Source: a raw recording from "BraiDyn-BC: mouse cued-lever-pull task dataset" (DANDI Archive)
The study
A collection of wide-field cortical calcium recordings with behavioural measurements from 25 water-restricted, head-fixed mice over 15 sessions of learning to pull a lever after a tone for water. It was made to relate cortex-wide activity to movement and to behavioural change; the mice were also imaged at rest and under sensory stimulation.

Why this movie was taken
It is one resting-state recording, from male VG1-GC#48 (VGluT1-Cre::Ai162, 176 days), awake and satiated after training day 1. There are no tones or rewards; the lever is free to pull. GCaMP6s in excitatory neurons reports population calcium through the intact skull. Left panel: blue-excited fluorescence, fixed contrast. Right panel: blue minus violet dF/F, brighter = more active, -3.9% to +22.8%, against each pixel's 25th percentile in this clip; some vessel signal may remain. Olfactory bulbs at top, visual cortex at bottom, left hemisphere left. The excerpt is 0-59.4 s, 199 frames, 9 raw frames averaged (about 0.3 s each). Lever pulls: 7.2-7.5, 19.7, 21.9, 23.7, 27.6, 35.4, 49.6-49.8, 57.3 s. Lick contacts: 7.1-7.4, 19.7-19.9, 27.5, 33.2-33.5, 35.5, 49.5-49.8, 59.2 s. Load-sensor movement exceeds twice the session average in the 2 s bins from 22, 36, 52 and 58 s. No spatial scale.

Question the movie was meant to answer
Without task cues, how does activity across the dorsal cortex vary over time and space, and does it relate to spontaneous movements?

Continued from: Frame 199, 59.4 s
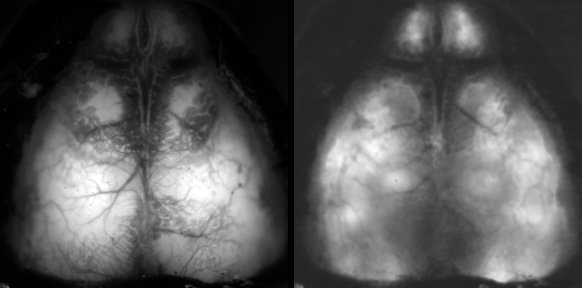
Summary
Excitatory neurons across the dorsal cortex form mostly bilateral networks, probably linked by callosal, thalamic and neuromodulatory connections. GCaMP6s shows them switching within about 0.3-1 s. A quiet medial frontal-retrosplenial network (0.0, 4.8, 12.3, 31.8-32.1, 47.7 s) alternates with anterolateral frontal patches, probable limb somatosensory cortex and posterior visual-temporal states. Limb cortex exceeded about 7% on average across both sides only around logged pulls, licks or large load-sensor movements (7.5, 19.8, 21.6-24.3, 27.6, 33.3, 36.0-37.5, 49.8, 52.5 and 57.6 s onward). The strongest frontal flares came both at a pull (35.4 s) and without any logged event (39.9, 45.6 s). Frontal activity preceded the pulls at 19.7 and 27.6 s, but visual cortex led at 21.3-21.6 s, so no single order is required. Activity often ended frontally first, leaving limb or posterior cortex active (20.4, 28.5, 34.8, 53.7 s). A broad surge and shutdown also occurred without logged pulls or licks (14.7-15.6 s). From 58.2 s visual cortex faded while frontal-lateral activity persisted to 59.4 s. The olfactory bulbs followed limb and posterolateral cortex by about 0.3 s. The midline vessel signal flashed with several movements, probably because the sinus and veins briefly held less blood.

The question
The movie answers partly. It clearly shows that activity without task cues varies between regional networks, from the medial pattern at 0.0 s to frontal patches with a right visual focus at 29.4 s, limb-posterior activity at 36.9 s and near-global activation at 59.4 s. The relation to movement depends on region. Across 2 s bins, limb and posterolateral cortex track the load sensor closely (r about 0.87), visual and medial cortex less so (about 0.6-0.7), and anterolateral frontal cortex not at all (r = 0.04). The link is not fixed: the 23.7 s pull added no obvious surge, and the 14.7 s surge had no logged pull or lick. One minute, coarse movement bins without face or paw video, and slow GCaMP6s cannot separate preparation, feedback and arousal.

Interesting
1. Frontal cortex often falls below baseline while limb or posterior cortex stays active (15.6, 34.8, 37.8 s). This could be a travelling shutdown or local inhibition. The order is moderately certain; the mechanism is not. Blood volume probably adds little, because the implied violet-excited signal in frontal cortex changes by only about 1%. Recording spikes and inhibitory neurons would test it.

2. The bulbs track body movement (r = 0.84) and limb cortex (r = 0.75, about 0.3 s later), but not the frontal patches (r = -0.2), and so stay bright through frontal troughs (37.8, 50.1-52.5 s). Movement-linked sniffing may drive them; breathing is known to change with body movement (PMC8802326). Limb cortex and the bulbs kept this order in recordings of two other resting mice and of this mouse in the task. The association is fairly secure, the cause speculative. Nasal airflow recording and odour-free air would test it.

3. Right visual cortex is often more active than left (21.6, 29.4, 52.5 s), despite bilateral activity elsewhere. It could reflect uneven visual input or local internal drive. The bias is modest: right exceeded left by more than 1% in 44% of frames and left exceeded right in 26% (as at 11.1 s), and optical differences could contribute. Recording in darkness with eye tracking, over more sessions and mice, would test it.

